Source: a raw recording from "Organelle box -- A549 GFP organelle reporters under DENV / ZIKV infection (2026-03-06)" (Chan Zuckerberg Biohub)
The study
Live A549 human lung adenocarcinoma cells, each well carrying one GFP-tagged organelle marker, were imaged in 3D every 6 hours on a spinning-disk confocal: two uninfected replicate wells, one Dengue-infected and one Zika-infected. The record states no hypothesis.

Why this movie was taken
It is one uninfected control field, from well B1, in a collection that allows comparison with infected wells; this marker has 18 uninfected, 9 Dengue and 8 Zika fields. It was not chosen for what it shows. Left: GFP-tagged MAP4, a microtubule marker, as the archive's maximum projection, which may not span the cells' whole depth; gamma 0.7, brightest parts may saturate. Right: one plane of label-free phase reconstructed from brightfield. Machine-predicted nucleus and membrane channels are not shown, and no channel reports infection. Four frames, at 0, 6, 12 and 18 h after the first; 0.353 µm per pixel in the file. Cells can move, divide or detach unseen between frames. Contrast is fixed; bleaching, drift and focus are uncorrected. Fields of one well may overlap and are not independent replicates.

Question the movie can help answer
Without virus, what do the cells' number, arrangement, shape and MAP4 signal look like over 18 h, as a baseline for infected wells?

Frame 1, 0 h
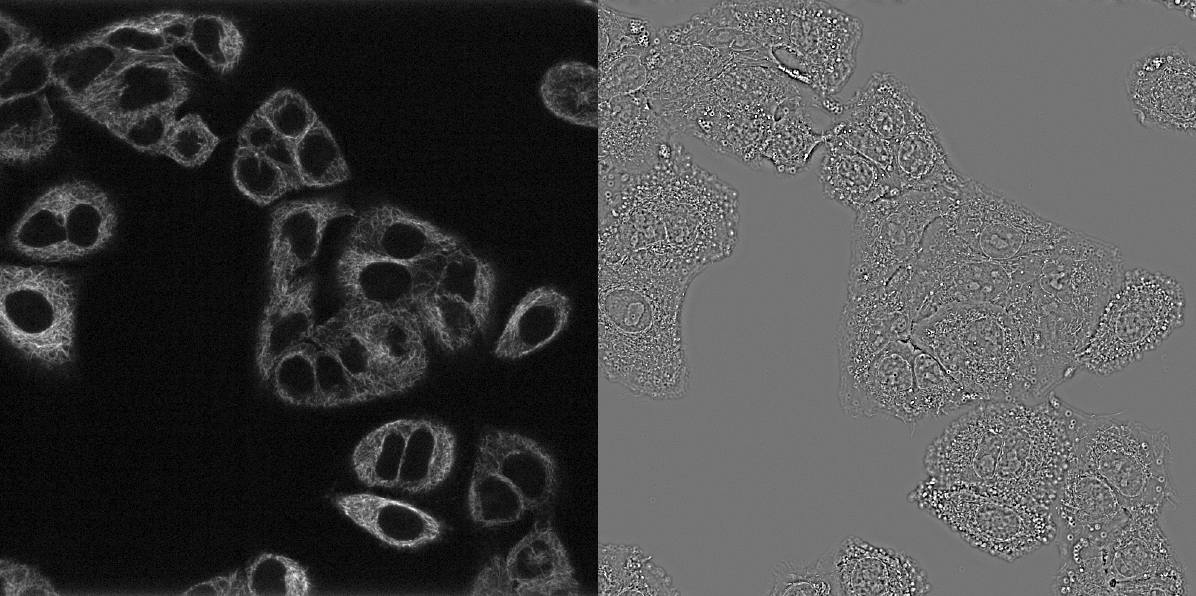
These A549 cells, an epithelial line from a lung adenocarcinoma, are spread in interphase. Phase shows most of them already touching in one branching sheet, with bare substrate around it that leaves room to migrate and divide. MAP4 binds along microtubules and helps stabilise them; the microtubules in turn position organelles, carry vesicles and, at mitosis, are rebuilt into a spindle. In other work, dengue and Zika gather ER membranes, and in some cell lines microtubules, beside or around the nucleus [PMC8699624, PMC10766649], so this uninfected field shows how much the network changes through ordinary growth and movement alone.

Tagged MAP4 decorates a dense filament mesh that wraps around the nuclei and is excluded from them, leaving smooth dark ovals. No clear spindle is visible. Two elongated nuclei lie side by side within one rounded outline, separated by a thin MAP4-lined partition; they could be recent daughters or a binucleate cell, and one frame cannot decide. Two spindle-shaped cells look isolated in MAP4 but abut neighbours in phase, one against the central island and one against the paired nuclei. The latter, like a large cell at the left edge, has a markedly brighter mesh than the central island, probably because it is thicker or carries more tagged protein. The thin margins seen in phase beyond the MAP4 signal probably lie outside the projected depth, so MAP4 outlines understate cell area, here by roughly 40%.

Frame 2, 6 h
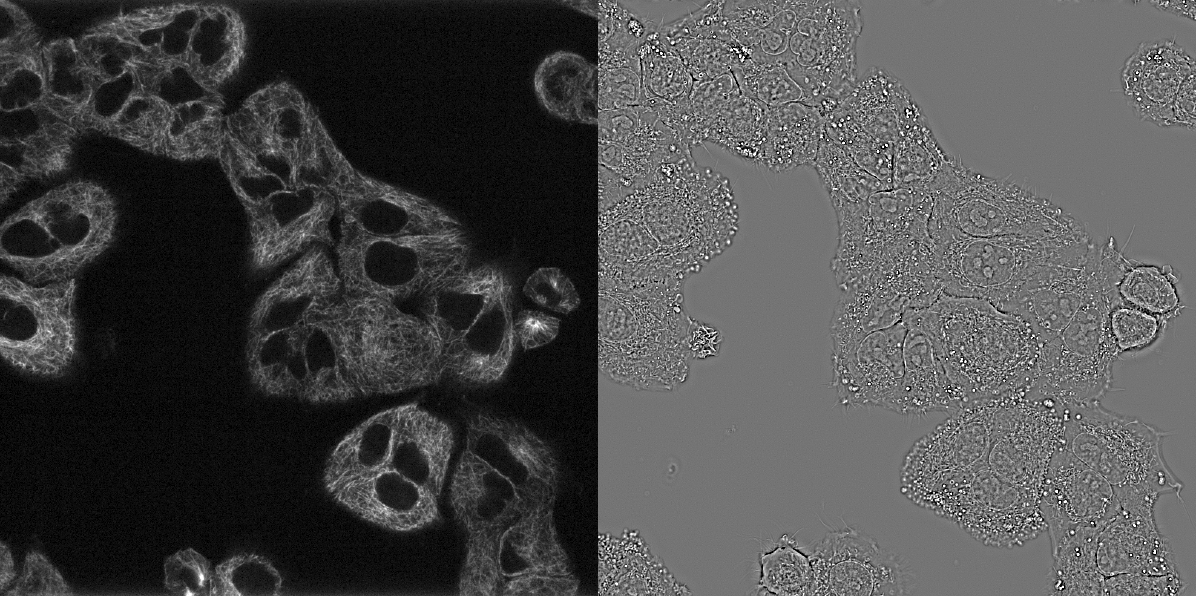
At least one cell has probably divided. Where the spindle-shaped cell lay against the central island, two small rounded cells now touch, each much smaller than it was. In one, MAP4 filaments radiate from a bright focus, as expected when a centrosome regrows an interphase array after mitosis. Their size and pairing suggest daughters not yet respread, though the spindle and cleavage fell between frames. A third small, rounded cell at the lower edge, fringed by retraction fibres and holding a bright MAP4 bar beside its nucleus, may be at a similar stage, but the frame cuts it off.

The other spindle-shaped cell, already abutting the paired nuclei in phase, has lost its taper, so the three nuclei form a compact trio. The partition between the pair persists and the nuclei have splayed apart, favouring two cells over one binucleate cell without settling it.

MAP4 now bridges islands that looked separate, and mesh covers the nuclear region of a large central cell. Phase showed those islands already joined at 0 h, and MAP4-covered area has grown by about a third while cell-covered area grew by only about 7%. Much of this therefore probably reflects a shift in projected depth toward flatter cell regions, rather than new contacts or microtubule growth.

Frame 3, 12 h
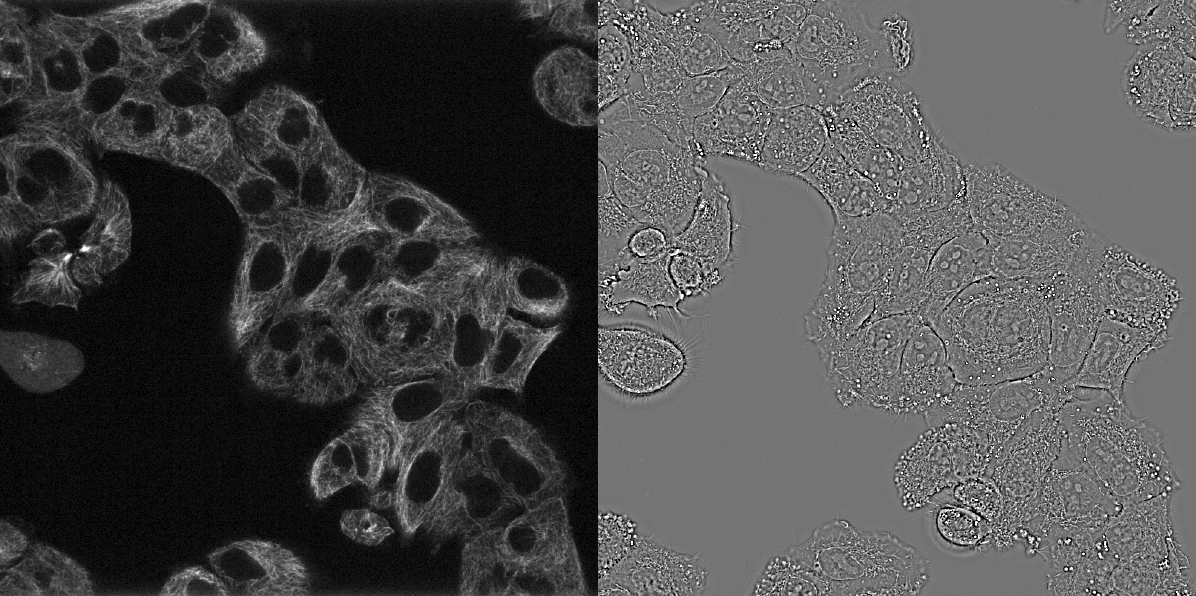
Growth continues without virus: one cell at the left edge is probably in mitosis. It has contracted to a smooth oval edged with fine retraction fibres in phase, and its MAP4 is diffuse with no nucleus-shaped gap, as expected once the interphase array disassembles and the nuclear envelope breaks down. A small cluster of short filaments lies near its middle, perhaps part of a spindle mostly outside the projected depth; no bipolar spindle is resolved.

Just above, MAP4 filaments fan from two bright foci on either side of a narrow dark gap, suggesting daughters respreading while still joined by a midbody bridge; two small domed bodies in phase fit daughters that have flattened only at their edges. The earlier small pair is no longer rounded; flattened cells with interphase mesh now occupy that edge, supporting division, though their identities are uncertain.

The compact trio has opened. One nucleus lies in an elongated cell and another in a cell filling the gap to the central island, while two close-set nuclei at the outer end still have a MAP4-lined partition between them. Nuclei here now exceed three and cannot be matched to the trio, so the binucleate question stays open. Two small rounded bodies beside them, one with a compact MAP4 mesh, could be new daughters or loosely attached cells. The large central cell's nuclear region is partly uncovered, consistent with changing depth, and in phase a line divides it into what look like two abutting nuclei.

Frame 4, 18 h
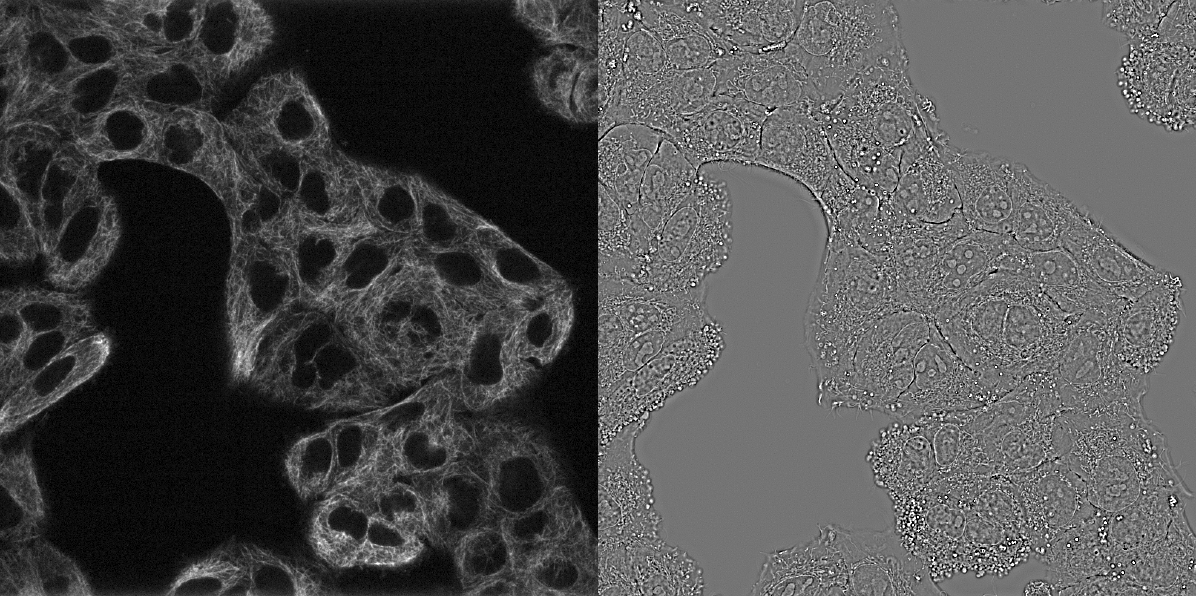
Every clearly visible cell is back in interphase, so the rounded states of the last interval probably ended in rebuilt MAP4 mesh within six hours, although no cell was followed through division. The rounded cell with diffuse MAP4 at the left edge is gone. Several spread cells with filament arrays hold its place, consistent with completed mitosis, but one division yields only two daughters, so others probably crawled in from outside the field. The bright paired foci above have also disappeared. A flattened cell with an elongated nucleus now occupies that edge, as expected after a midbody bridge is cut, though abscission itself was not seen.

Below the central island, the two small rounded bodies have given way to adjoining spread cells with a dense mesh, favouring attached daughters over loose cells. The large central cell keeps its place, and phase now clearly shows two abutting nuclei inside one ring of granules, so it is probably binucleate.

The island's concave margin remains smooth, with MAP4 bundles running along it and converging at its lower corner. The edge cells are probably stretched between anchored neighbours; contractile actin could contribute but is unlabelled. Over 18 h, cells came to cover about 72% of the field, up from about 56%, so the baseline is growth into free space and rearrangement with the interphase network preserved.

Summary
Uninfected A549 cells keep a MAP4-decorated microtubule mesh around the nucleus, probably dismantle it to divide, and rebuild it as daughters respread. At 0 h, mostly interphase cells looked like separate islands in MAP4, but phase showed most already touching in one branching sheet. By 6 h, two small touching cells had replaced a spindle-shaped cell beside the central island. One carried a radial MAP4 focus, so a division had probably just finished; another small rounded cell sat at the lower edge. At 12 h, a smooth oval cell at the left edge had diffuse MAP4, no nuclear gap and retraction fibres, consistent with mitosis, while paired foci just above suggested daughters still joined by a midbody. By 18 h, spread cells with filament arrays occupied all these sites. Division, migration and respreading together filled free space, raising cell-covered area from about 56% to 72% of the field. No bipolar spindle or cleavage was resolved, so the division sequence is pieced together from different cells caught at different stages.

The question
Partly answered. All four frames show an uninfected baseline: visible nuclei rise from roughly 35–40 to 50–55 by eye, including arrivals from outside, the sheet spreads while keeping free edges, and most cells retain a filamentous perinuclear mesh. Rounding, small cell size, bright foci and diffuse MAP4 occur without virus (6 and 12 h), so none alone would indicate infection. By 18 h these states had resolved into spread interphase cells. The movie cannot give division rates, because cells enter from outside and six-hour gaps hide events. MAP4 brightness and coverage vary with cell thickness and projected depth: MAP4 area jumped by a third in the first 6 h while cell area rose about 7%, and in one uninfected field of the other well MAP4 area fell while the cells spread. Islands joining in MAP4 are therefore mostly not new contacts, and phase is the better measure of cell area. One field cannot define normal variation or show a viral effect.

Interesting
1. A large central cell keeps its place while neighbours rearrange, and at 12 and 18 h phase shows two abutting nuclei inside one ring of granules. It is probably binucleate, perhaps after failed cytokinesis or fusion. Confidence is moderate: when it became so is unclear, since mesh and granules hid the region earlier, and cells can overlap. DNA staining, membrane labelling and faster 3D tracking would test this.

2. The concave margin is smooth at 12 and 18 h, with MAP4 bundles along it. Edge microtubules may align with a contractile actin cable spanning anchored cells. The alignment is clear but not special: filaments run about as parallel to the sheet's outer edge and to a convex cell edge, so confinement at any free edge could explain it, and tension is a guess. Actin and phospho-myosin labelling, laser cutting of the edge and myosin inhibition would test it.

3. MAP4 in the 12 h oval cell is mostly diffuse, with a few short filaments near its middle. In other work, mitotic phosphorylation weakens MAP4's binding to microtubules [PMC12830715], so release from filaments could add to array disassembly. In other fields of this dataset, one uninfected, rounded cells show the same diffuse pool around a bright spindle or aster, so MAP4 is not wholly released and a spindle here may lie out of depth. Confidence is moderate to high for mitosis and low for mechanism. Tubulin and DNA co-imaging every few minutes, plus phosphorylation-site mutants, would separate the two.

